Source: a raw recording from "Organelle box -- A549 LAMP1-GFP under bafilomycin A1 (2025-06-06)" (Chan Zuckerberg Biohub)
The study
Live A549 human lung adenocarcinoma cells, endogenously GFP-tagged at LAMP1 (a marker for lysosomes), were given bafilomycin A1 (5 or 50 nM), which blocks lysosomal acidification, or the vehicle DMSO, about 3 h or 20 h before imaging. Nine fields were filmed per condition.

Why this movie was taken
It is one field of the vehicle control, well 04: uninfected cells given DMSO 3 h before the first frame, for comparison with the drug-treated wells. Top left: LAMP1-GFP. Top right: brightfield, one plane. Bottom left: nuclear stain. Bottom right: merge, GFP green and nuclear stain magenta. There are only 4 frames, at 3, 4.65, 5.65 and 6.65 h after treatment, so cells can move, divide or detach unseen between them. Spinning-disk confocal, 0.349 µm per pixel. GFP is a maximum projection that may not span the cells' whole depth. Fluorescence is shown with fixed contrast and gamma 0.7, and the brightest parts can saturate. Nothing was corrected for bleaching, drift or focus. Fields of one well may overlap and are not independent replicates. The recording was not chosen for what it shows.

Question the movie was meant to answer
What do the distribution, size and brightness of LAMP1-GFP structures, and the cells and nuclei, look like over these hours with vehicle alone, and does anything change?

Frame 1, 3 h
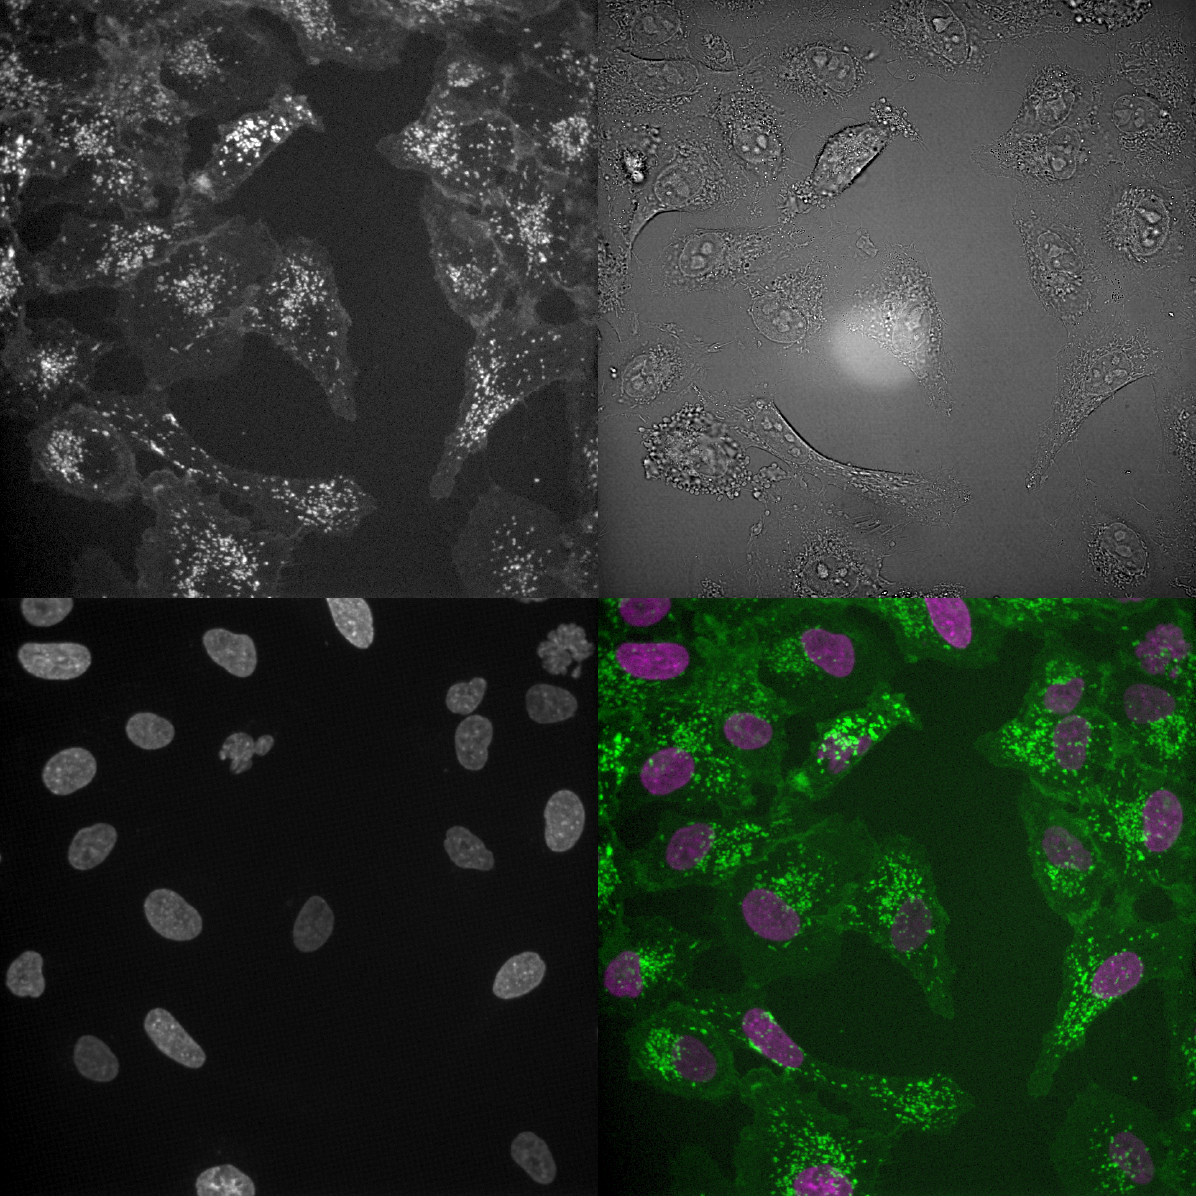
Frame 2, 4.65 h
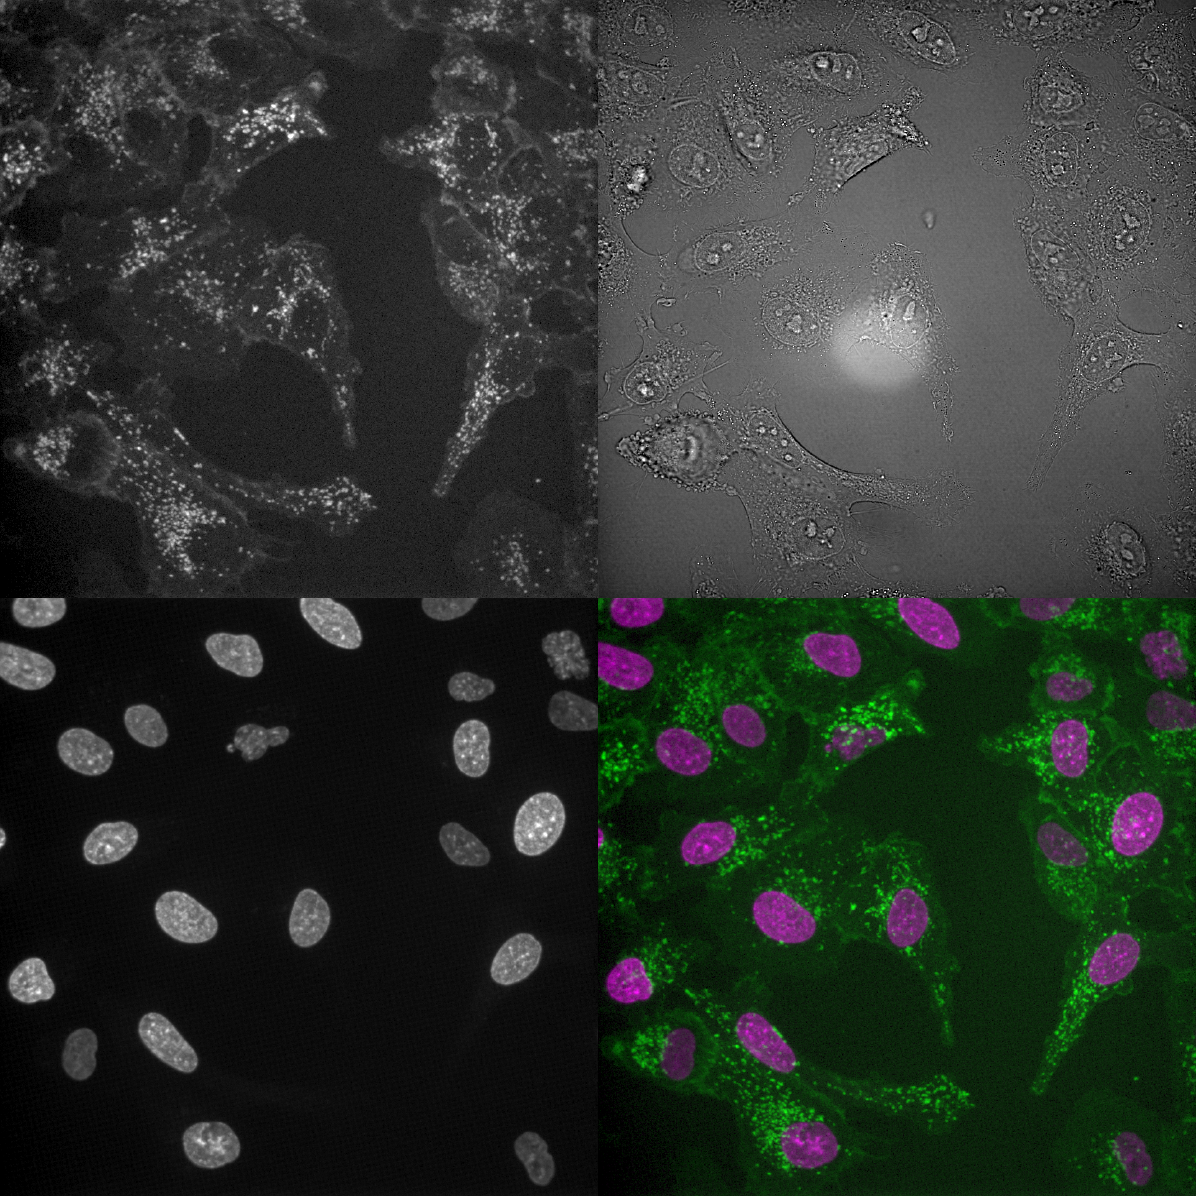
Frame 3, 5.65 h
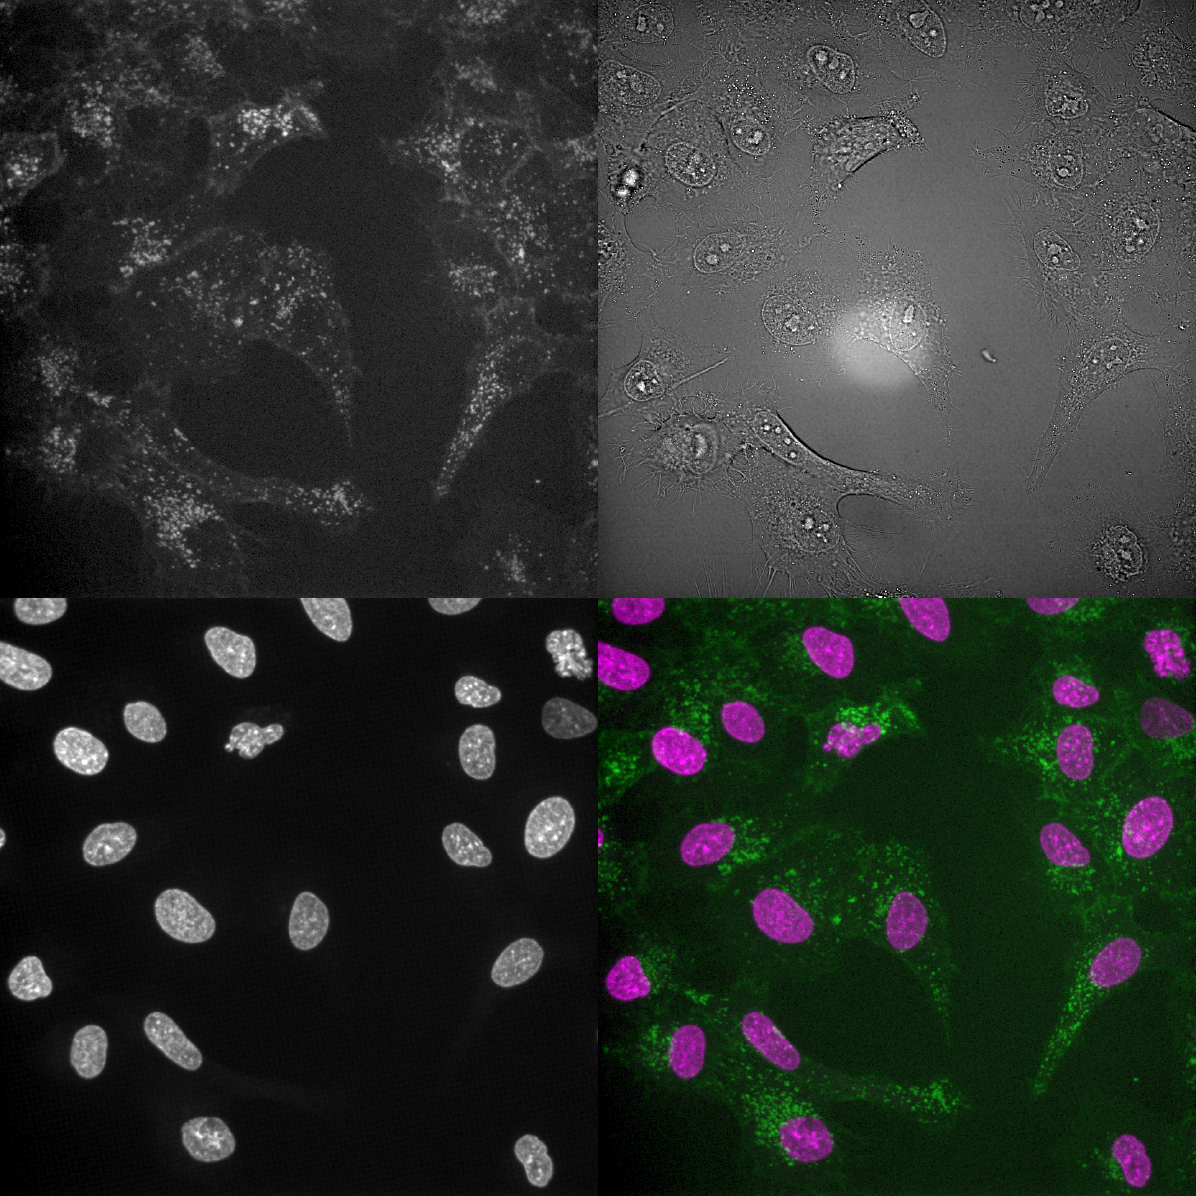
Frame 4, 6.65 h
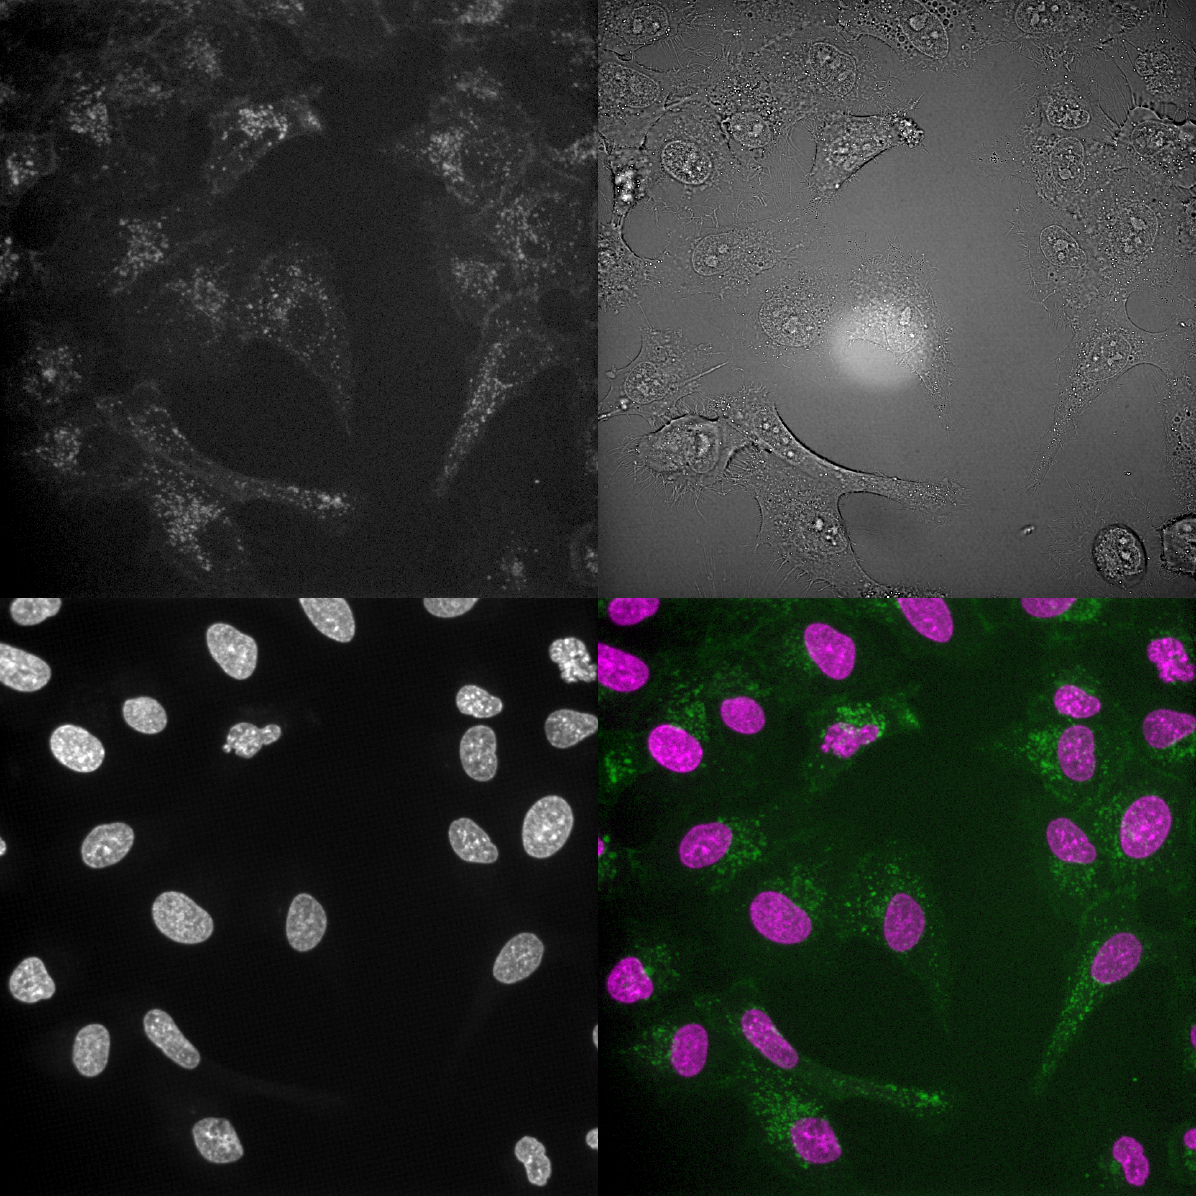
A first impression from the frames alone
Nuclear stain rises in staggered, cell-specific jumps. Seen: neighbouring nuclei brighten in different intervals. One central nucleus and the far-right nucleus gain by 4.65 h, the multilobed and lower-left nuclei by 5.65 h, and the dim upper-right nucleus by 6.65 h. By the end most are similarly bright. Established: live-cell DNA dyes can be limited by uptake and efflux. Inference: cells may cross a permeability or efflux threshold at different times, through transporter heterogeneity, cell-cycle state or membrane stress. Uniform dye equilibration would not give this order, though focus may contribute.

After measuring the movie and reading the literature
Nuclear dye brightens at different times in neighbours
In untreated lung cancer cells the nuclear stain rises up to about four-fold over a few hours, in different intervals for neighbouring cells, so its brightness is not a steady measure of DNA; why each cell takes up dye when it does was not tested.

What is seen. Nuclei in this vehicle field do not brighten in step. Of 15 whole nuclei, 9 made their largest gain by 4.65 h and 6 by 5.65 h. Gains in the first interval ran from 1.2- to 3.5-fold; in the last hour none exceeded 1.15-fold. An edge nucleus, outside the 15, waited until 6.65 h. All six nuclei checked by name behave as the first reader described. Edge sharpness stays flat while a blurred control halves, so defocus is unlikely.

How far it goes. Over five 3 h fields, 61 nuclei, 16 crossings of 70% of maximum fall in the first interval, 39 in the second and 3 in the third. Timing is therefore partly staggered and largely shared. In the DMSO 20 h field all 12 nuclei have their largest rise in the first interval. Frame-2 brightness is broadly distributed and slow cells already creep upward, so a switch is not shown, and hourly frames could turn a smooth rise into a jump. The rise occurs in DMSO and bafilomycin alike.

What it may mean. In 42 of 61 nuclei uptake is more than twice as fast in the second interval as the first. Constant-rate uptake from constant dye cannot do that; a shared change of dye, medium or light, or failing efflux, could. Main-field mean intensities converge, which fits a signal first limited by dye access, but all-nuclei totals narrow only from CV 0.38 to 0.30. Stress is plausible: 20 h vehicle cells brighten, then many shrink and bleb. Against a simple stress readout, rising cells in the 3 h fields move like the rest and lose no more GFP, and one bafilomycin nucleus stays dim. Neighbours do not rise together beyond chance. Efflux, stress and light were not tested, and the record does not give the dye or when it was added.

What is known. A549 cells vary in Hoechst export through ABCG2 (PMC5113006), and live Hoechst saturates by DNA content in H322 cells (PMC6123973). I found no film of this partly staggered timing in a brief search, but its ingredients are known. The practical point for these six fields is that nuclear-stain intensity is not stable over the recording and should not be read as DNA content in early frames. Deciding the cause needs an efflux inhibitor, an impermeant dye, minute-scale z-stacks and an unilluminated control.

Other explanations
1. Dye equilibration, with cell-specific rates and/or a shared change such as later dye or medium addition or warming (35%). For: universal, saturating, 39 of 58 crossings in one interval. Against: constant rates alone cannot give 42 of 61 accelerations; a purely uniform change cannot give main's 9/6 split.
2. Membrane rupture (8%). Against: GFP change no different in rising cells (p 0.84, 0.11), GFP texture loss smaller (-0.379 v -0.491 log2, p 0.003). Mild leak not excluded.
3. Chromatin access or light-driven brightening of bound dye (7%). Texture contrast rises slightly. The perinuclear ring rises with the nucleus (p 2e-6, 2e-5), but at 1.3-1.5% of the nuclear rise it may be halo, so it does not separate this from uptake.
4. Focus, height or projection (3%): edge test negative in main; in bafilomycin 5 nM one correlation is borderline (rho 0.55, p 0.06).
5. Cell cycle or neighbours (2%): DNA replication cannot give over two-fold rises. Nearest-neighbour similarity is not above chance (p 0.24-0.87). But initial total correlates with final total (rho 0.32-0.74), and in bafilomycin 50 nM early rise correlates with final total (rho 0.75), so DNA content or size may influence timing there.

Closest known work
Nearest opened: PMC5113006 (passages). Same A549 line; Hoechst 33342 staining differs between cells with ABCG2 efflux (side population about 18-20%), with dynamic membership and kinetic modelling. Differs: flow-cytometry snapshots and simulation, not films of each nucleus.
PMC6123973 (passages): time-lapse of integrated Hoechst in 50 H322 cells, saturating at about 100 min (8C about 20 min later). Same: saturation by DNA content. Differs: no staggered late rises in passages read; figures not viewed.
PMC11468280 (passages): Hoechst dose and phototoxicity. PMC3599614 (passages): 6 h Hoechst in neurons without evident toxicity. PMC7948979 (abstract; opened but no match): Ca2+-triggered Hoechst 33258 uptake. PMC2247179 (not opened): Hoechst uptake and drug resistance.
Left as new: only the filmed, partly staggered timing in A549 nuclei.

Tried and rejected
Focus: edge test with blur control (the a check version returned NaN from a bug). Neighbour clustering: none. Motility or shape change at the rise: no difference. GFP loss at the rise: none. Convergence of putative 2N totals: in main CV 0.43, 0.47, 0.09, 0.10 (n=10), but chosen on frame-4 value; across all main nuclei totals narrow only from 0.38 to 0.30, and in one DMSO field the selected group (n=5) is still 0.32 at frame 3, so DNA-limited saturation is suggested, not shown. Displacements are relative to the field median, so drift is only partly removed.
Processing: whether the nuclear panel is one plane or a projection is not stated. Fixed contrast and an inverted gamma affect size of ratios, not which neighbour rises when; black-point clipping could exaggerate fold changes. Frame spacing can make a smooth rise look like a jump. A plane or projection missing part of a nucleus remains possible.

